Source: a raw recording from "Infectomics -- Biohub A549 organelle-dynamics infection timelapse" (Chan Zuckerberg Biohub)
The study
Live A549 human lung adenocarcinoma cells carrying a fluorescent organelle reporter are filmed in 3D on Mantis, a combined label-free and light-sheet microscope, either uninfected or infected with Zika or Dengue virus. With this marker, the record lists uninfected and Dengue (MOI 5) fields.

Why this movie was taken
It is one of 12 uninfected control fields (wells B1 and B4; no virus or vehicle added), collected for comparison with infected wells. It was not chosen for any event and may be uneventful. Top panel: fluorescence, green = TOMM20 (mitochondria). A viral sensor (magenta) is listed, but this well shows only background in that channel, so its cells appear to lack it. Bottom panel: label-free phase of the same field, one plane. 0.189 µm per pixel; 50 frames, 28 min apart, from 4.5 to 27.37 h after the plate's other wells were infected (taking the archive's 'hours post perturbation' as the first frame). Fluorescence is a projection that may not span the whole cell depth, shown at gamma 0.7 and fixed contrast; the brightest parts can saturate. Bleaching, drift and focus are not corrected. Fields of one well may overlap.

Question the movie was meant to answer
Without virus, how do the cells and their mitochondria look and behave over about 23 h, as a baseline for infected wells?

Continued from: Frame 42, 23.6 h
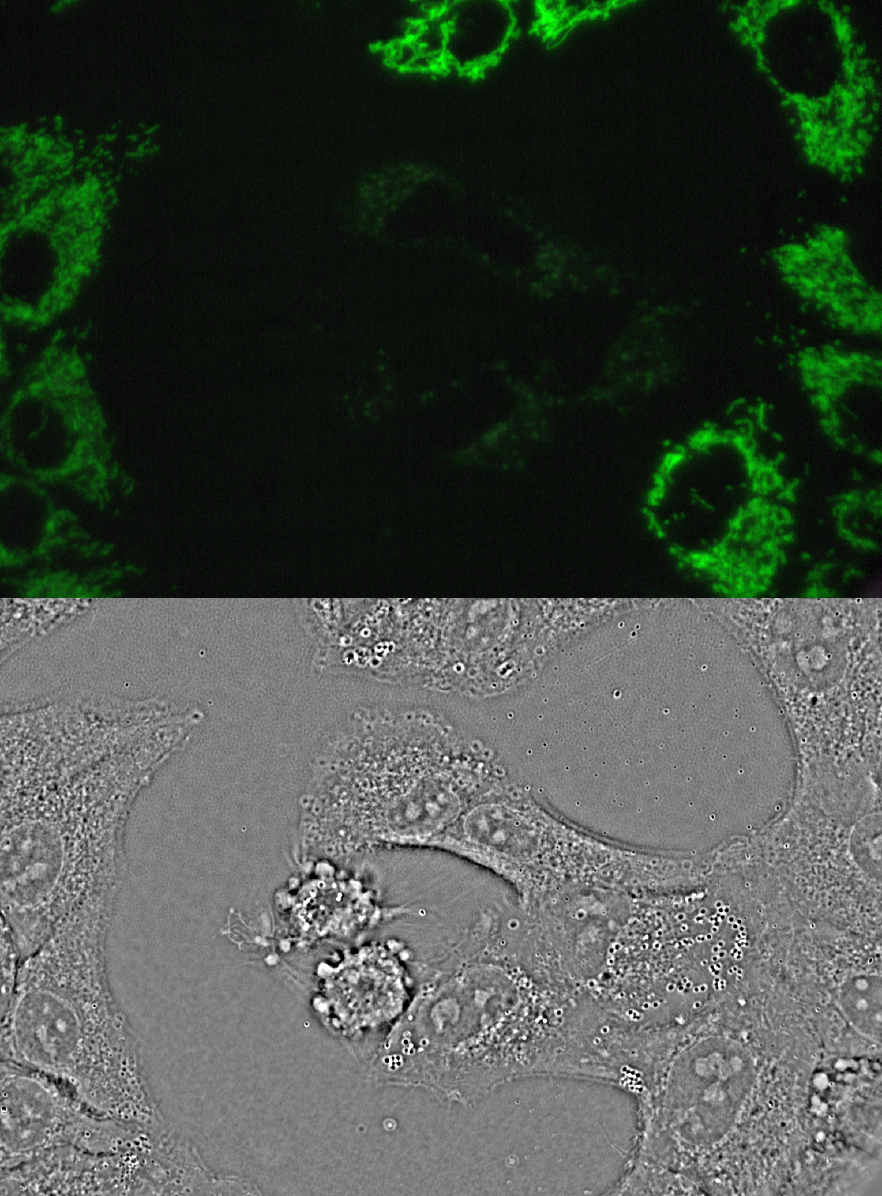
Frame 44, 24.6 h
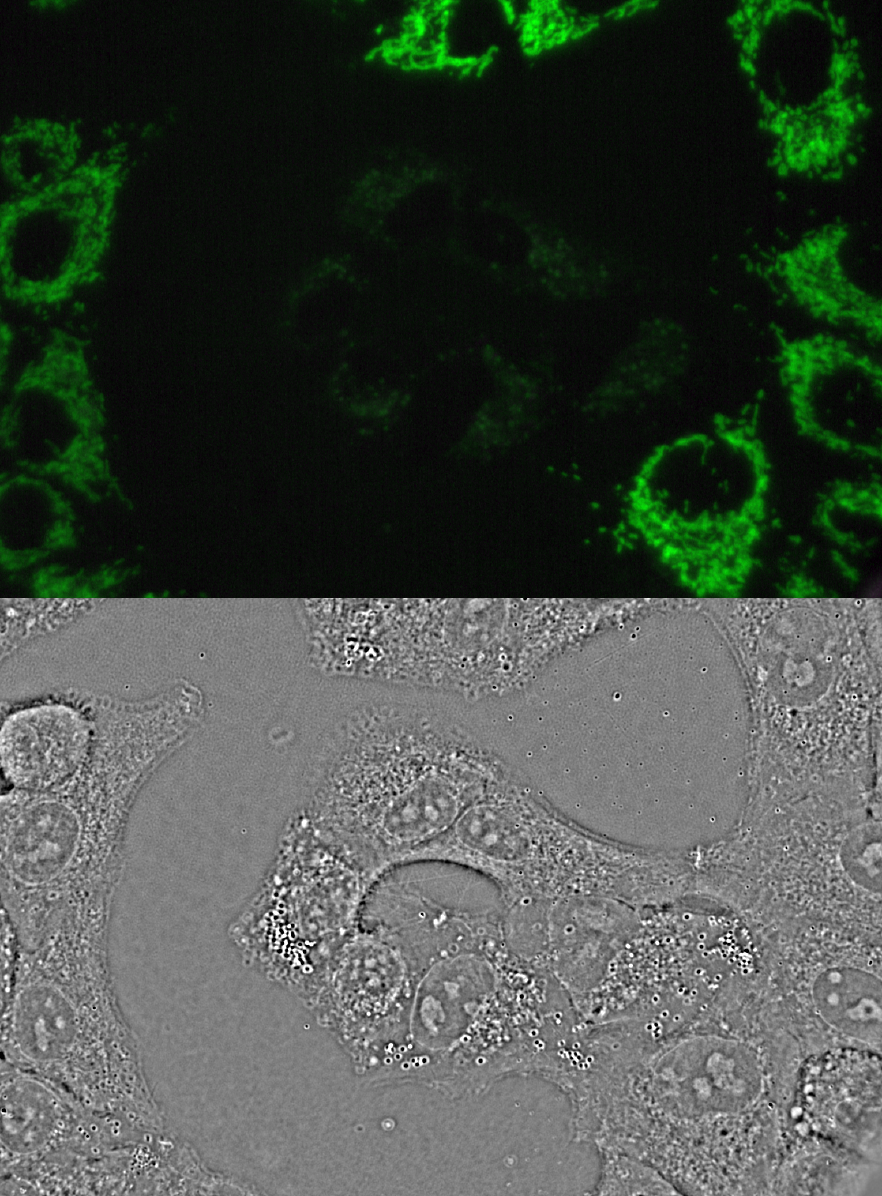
The island's two newest daughters survive: by 24.1 h both have absorbed their blebs and are flattening, and by 24.6 h both show nuclei again, so the blebbing was a passing feature of cytokinesis. Both stay reporter-dim, with faint TOMM20 specks around their nuclei. The outer daughter has much the larger granule cluster at its outer border, so granules were probably shared unevenly or regrouped quickly. Fine fibres span the gap beside them at 24.1 h. By 24.6 h spreading has narrowed it to a pocket beneath the upper cells' still-taut edge.

An upper-left neighbour is rounded at 24.1 h, with retraction fibres and short mitochondria scattered throughout it. By 24.6 h a compact body roughly 15 µm across lies fully in view, with mitochondria around a dark centre and a dark cleft at the field's edge. It has probably divided between frames, leaving a sister outside the field. At the lower right, the vesicle-lined daughter keeps its sharp edge beside its flatter sister.

The bright neighbour's edge re-enters the bay beneath the island by several micrometres, and its nucleus turns back slightly toward the island. Short mitochondria scatter ahead toward the lower island cell, while longer filaments again rim its nucleus, consistent with renewed transport toward the island.

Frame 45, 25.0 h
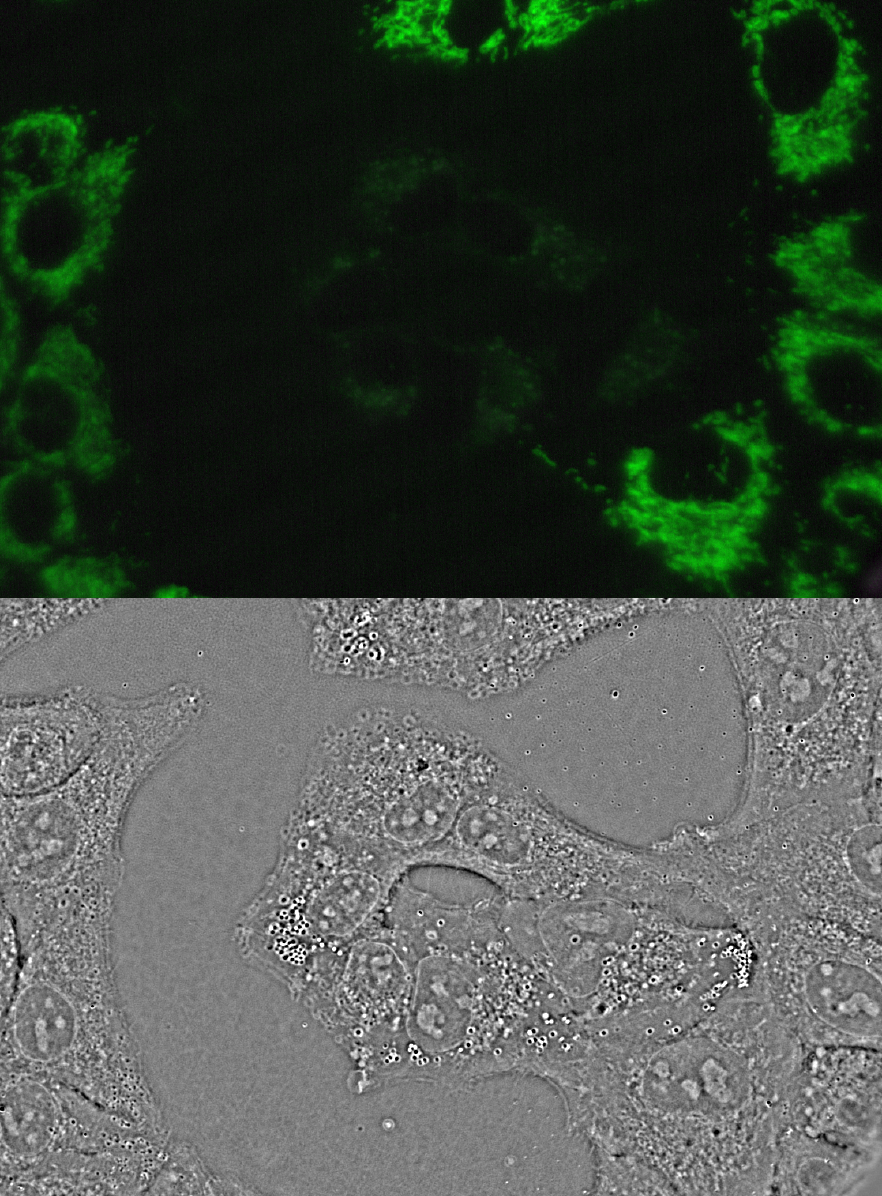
The island's two newest daughters are settling into interphase. Both are flat, with distinct nuclei and nucleoli, and their spreading shrinks the pocket beneath the upper cells' taut edge. At the lower right, the vesicle-lined daughter still has a sharp border, although its surface looks smoother. Mitochondria cup its nucleus and its sister's nucleus is visible beside it, so it looks like a slow-spreading daughter rather than a dying cell.

The upper-left cell has flattened, with a crumpled nuclear outline reappearing in its mottled centre and mitochondria rimming it. That fits a nucleus re-forming after division, although any sister lies outside the field.

The bright neighbour sends its scattered mitochondria farther toward the lower island cell, now in a sparse file led by an elongated piece. This strengthens the case for renewed transport along microtubules, and its nucleus starts to move the same way. The strand on the nucleus's island-facing side is gone, leaving a cup with one blunt arm. Softer focus makes fusion or fission hard to judge.

The right island cell's granules gather tightly at its far end, another rapid redistribution without virus.

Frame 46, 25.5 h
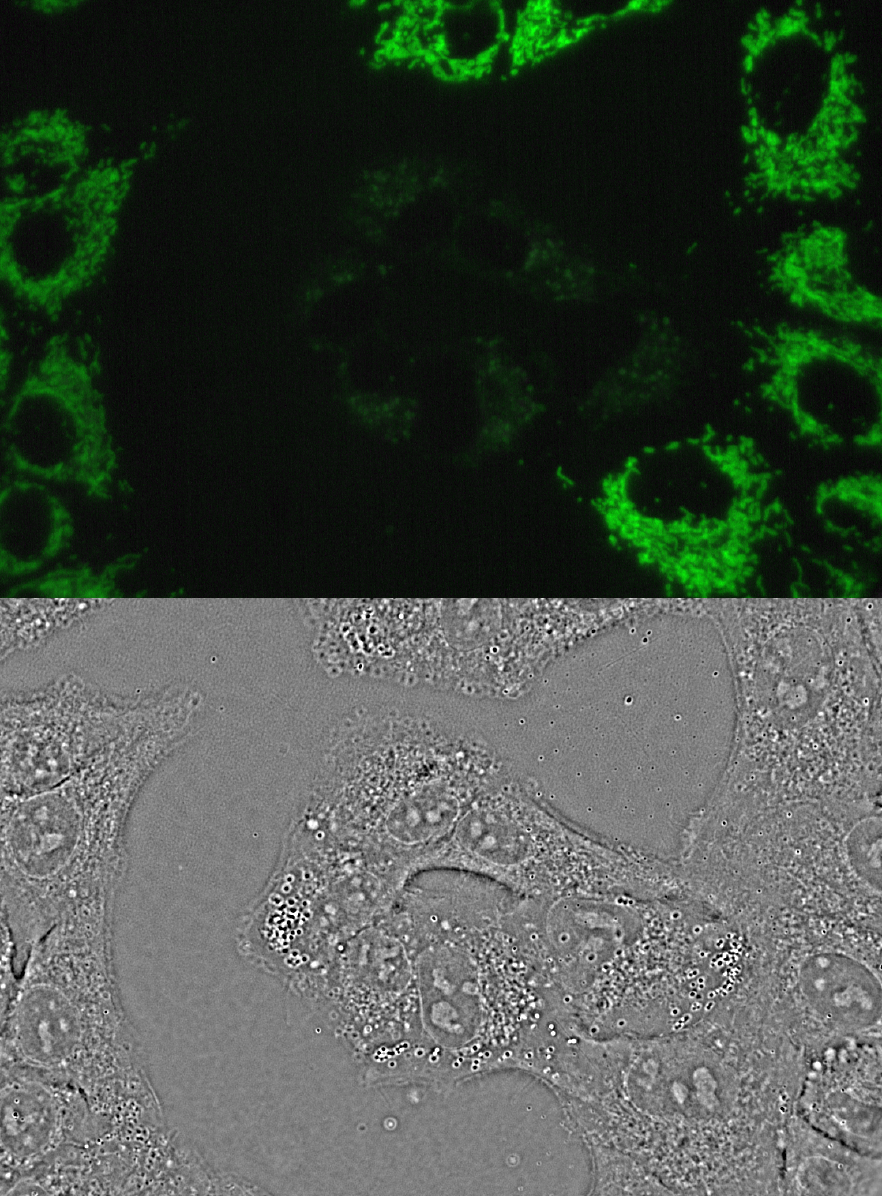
The bright neighbour swings its cell body back toward the lower island cell, and its mitochondria close around the moving nucleus. The nucleus shifts about 2 µm, a slow, steady pace, and a broken file of short mitochondria now crosses its formerly open, island-facing side. The scattered file ahead has thinned: one elongated piece remains, closer to the main network, so this second supply toward the island is discontinuous. Sharper fluorescence resolves many short rods in several cells, so their separation is not evidence of new fission.

Within the island, smooth cytoplasm now appears to fill most of the pocket beneath the upper cells' taut edge, so the sheet is nearly resealed. The right cell's granules loosen, and its border with the bright neighbour becomes a clear arc.

The upper-left cell has respread with a ruffled margin and several nucleoli, as a new daughter in early interphase would, which supports its having divided. At the lower right, the slow-spreading daughter still has a sharply curved, vesicle-lined edge against its flatter sister. A mitochondrial ring surrounds its nucleus, arguing for delayed spreading rather than death.

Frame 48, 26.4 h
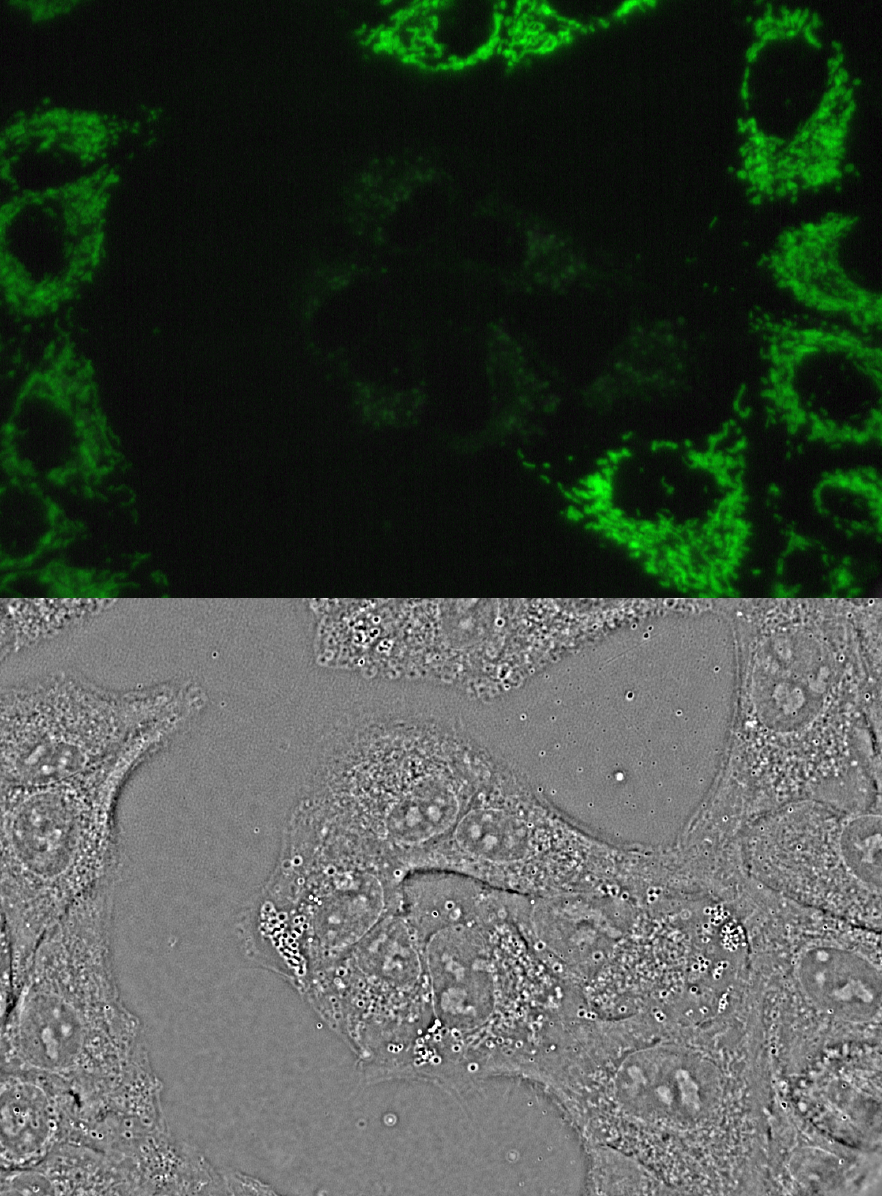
The bright neighbour renews mitochondrial supply toward the lower island cell. A file of short rods and longer pieces stretches to the island's edge by 26.0 h. By 26.4 h it is sparser, while the main mass has spread toward its base. A second arm, led by an elongated mitochondrion, now points up the cell's opposite side. The nucleus keeps moving toward the island at under 2 µm per frame, about 3.5 µm in all. Because the second arm extends the other way, the organelles are probably redistributing along separate microtubule tracks as well as being carried with the cell body.

In the island, the upper cells' taut arc flattens into a nearly straight seam against the cells filling the pocket, probably as their spreading relieves the bowed edge. The lower cell's granules leave its free border and side for a tight clump beside its daughter neighbour, while the outer daughter's granules press into a narrower cluster.

At the left, mitochondria withdraw from the process's base on its lower side although the process persists.

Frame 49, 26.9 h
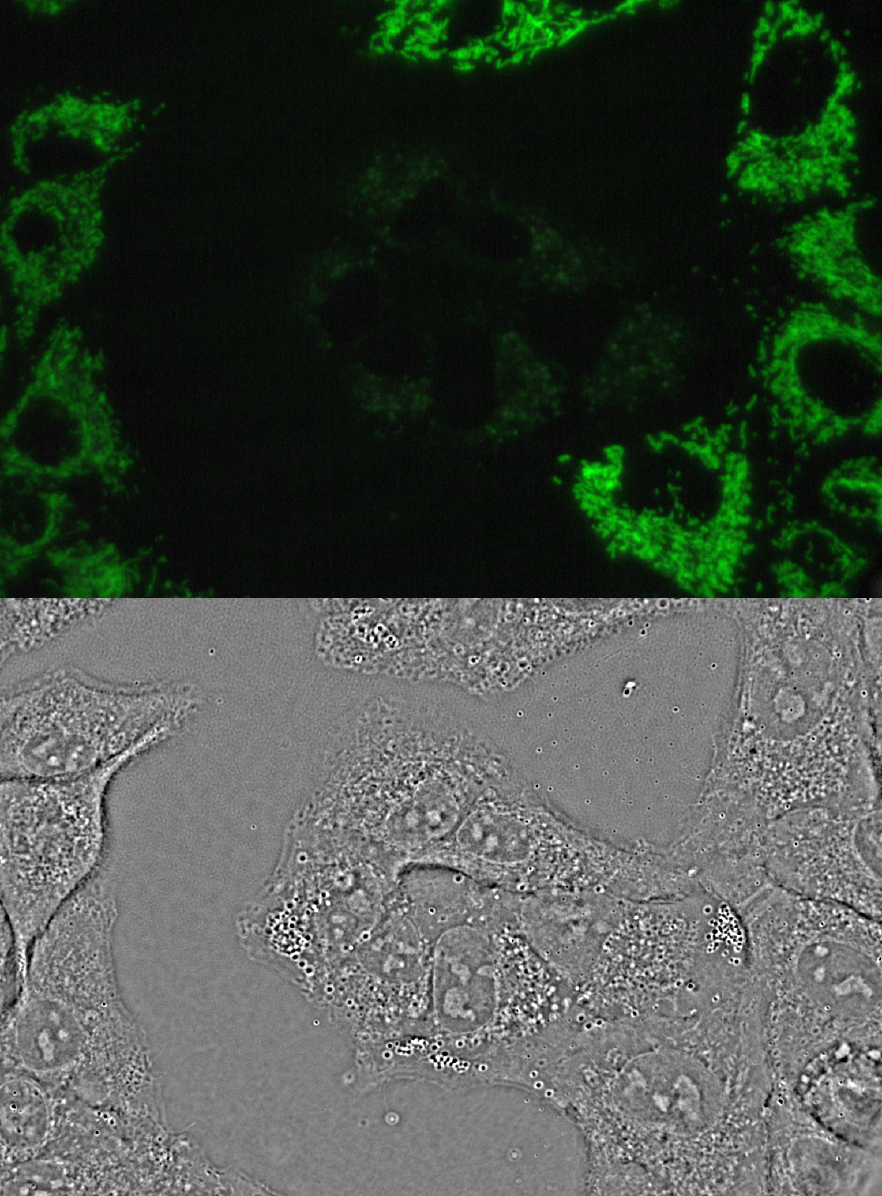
The bright neighbour withdraws most of its mitochondrial file from the lower island cell again, leaving two short pieces beside its main mass. A few faint specks at that island cell's lower flank could be stragglers in a thin process or the cell's own mitochondria. On the opposite side, the second arm broadens into a loose network with short rods leading it, so supply probably now favours those microtubule tracks. These repeated advances look like short-lived probing rather than lasting polarity.

At the left, the cell below the persistent process draws in its flanks to a narrow tail, with sharply refractile edges and a taut border with its upper neighbour. Its mitochondria close in around a smaller dark centre. Actomyosin contraction is thickening it, probably through retraction or early mitotic rounding.

In the island, the right cell's granules pack tightly at its far end again, while the lower cell's clump reaches the free border as a file. The taut seam persists.

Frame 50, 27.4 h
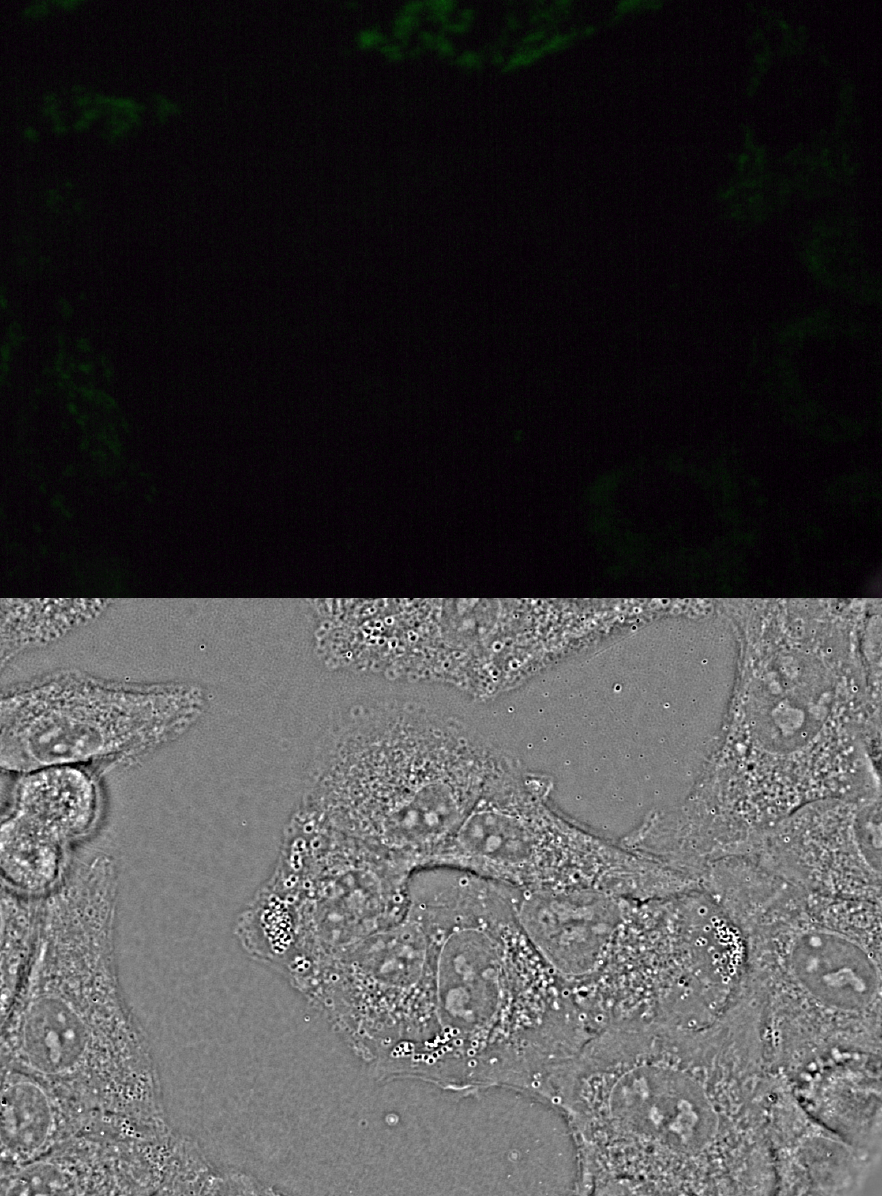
The cell below the persistent left process divides, so its contraction at 26.9 h was mitotic rounding rather than retraction. It is now two touching, compact spheres. Going from a tapered cell to two daughters within 28 minutes is fast, so it had probably already entered early mitosis by 26.9 h, with anaphase and furrowing between frames. The upper neighbour stays spread above them, while substrate opens beside the daughters as the mother's footprint shrinks.

TOMM20 signal dims and blurs abruptly in every cell. Two other uninfected fields of this well lose it in the same frame, while a field in another well does not, so the loss is in the well's illumination or focus. Phase still shows intact nuclei, nucleoli and attached margins, again arguing against sudden mitochondrial loss. Mitochondrial inheritance and the bright neighbour's supply therefore cannot be judged.

In the island, the seam beneath the upper cells bows again, so its tension was not lastingly relieved. Small ruffles rise on several free edges, and the right cell's tight granule clump spreads along its far border. Protrusion, division and granule transport thus continue to the end without virus.

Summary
A549 cells crawl, spread and divide as an epithelial island here, while their mitochondria and granules are continually repositioned, probably along microtubules. The reporter-dim trio becomes six cells through divisions first seen complete at 9.2, 12.4 and 23.6 h. Each mother rounds and splits within one or two frames, and the daughters respread, some within about an hour. Reporter-bright neighbours divide too: above the island (12.0–12.4 h), at the lower left (15.7–16.2 h), at the lower right (22.7–23.2 h), probably at the upper left (24.1–24.6 h), and at the left (27.4 h). Where labelled mitochondria can be followed, daughters inherit them and rebuild a ring around the nucleus. A bright neighbour reaches the island at about 13.8 h, sends mitochondria along its flank by 17.1 h, then withdraws them. It spreads into the open bay from 18.5 h, shifts its nucleus away from 19.9 to about 23.2 h, and moves back slowly after 24.1 h. Lamellae repeatedly form before mitochondria enter them, which fits actin-led protrusion followed by organelle transport. Blebbing daughters flatten by 24.6 h, and I saw no clear death. One lower-right daughter keeps a sharp, vesicle-lined edge to the end, but it has a nucleus and, until the signal is lost, mitochondria around it.

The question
The movie answers partly. Phase gives a clear baseline for cell behaviour: attachment, migration, division and granule redistribution continue to 27.4 h. Fluorescence shows that uninfected mitochondria range from branched filaments (4.5 h) to short, separate rods in a dividing cell (12.0 h), a dense network (15.7 h), a perinuclear crescent of short pieces (19.9 h) and a ring with scattered rods (24.6 h). Clustering, a perinuclear ring or short pieces alone would therefore not indicate Dengue infection, and recent division must be excluded first. Fission rates and respiration cannot be judged, because sampling is sparse, focus varies (it softens at 25.0 h in three fields of this well) and TOMM20 reports neither. The dim island contributes little mitochondrial data. The 27.4 h fluorescence is unusable, and two other fields of this well lose signal in the same frame. One field without a matched infected comparison cannot establish a viral effect.

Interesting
1. The island stays reporter-dim through three divisions (4.5–24.6 h). Dim cells also sit among bright ones in two other fields of this well, so expression is mosaic in these cells generally. This suggests heritable low expression or silencing, possibly clonal. I am confident of the persistence but not of its cause. Antibody staining for endogenous TOMM20, plus transgene copy and transcript measurements, would test it.

2. Granules in the island cells repeatedly gather into tight clusters and disperse, and one division leaves its daughters with unequal clusters (24.1–24.6 h). They may be droplets or lamellar bodies moved by motors. I am confident of the redistribution but unsure of their identity and how they were partitioned. Neutral-lipid and ABCA3 labels, faster 3D imaging and brief nocodazole treatment would help.

3. When the left cell divides, the exposed upper-cell border bows into a taut arc. It looks straighter at 26.4 h and bowed again at 27.4 h. This could be an actomyosin cable that forms when a dividing cell stops bracing its neighbours. I am moderately sure of the tension but not of a cable. Actin and myosin reporters, laser cuts and myosin inhibition would test it.

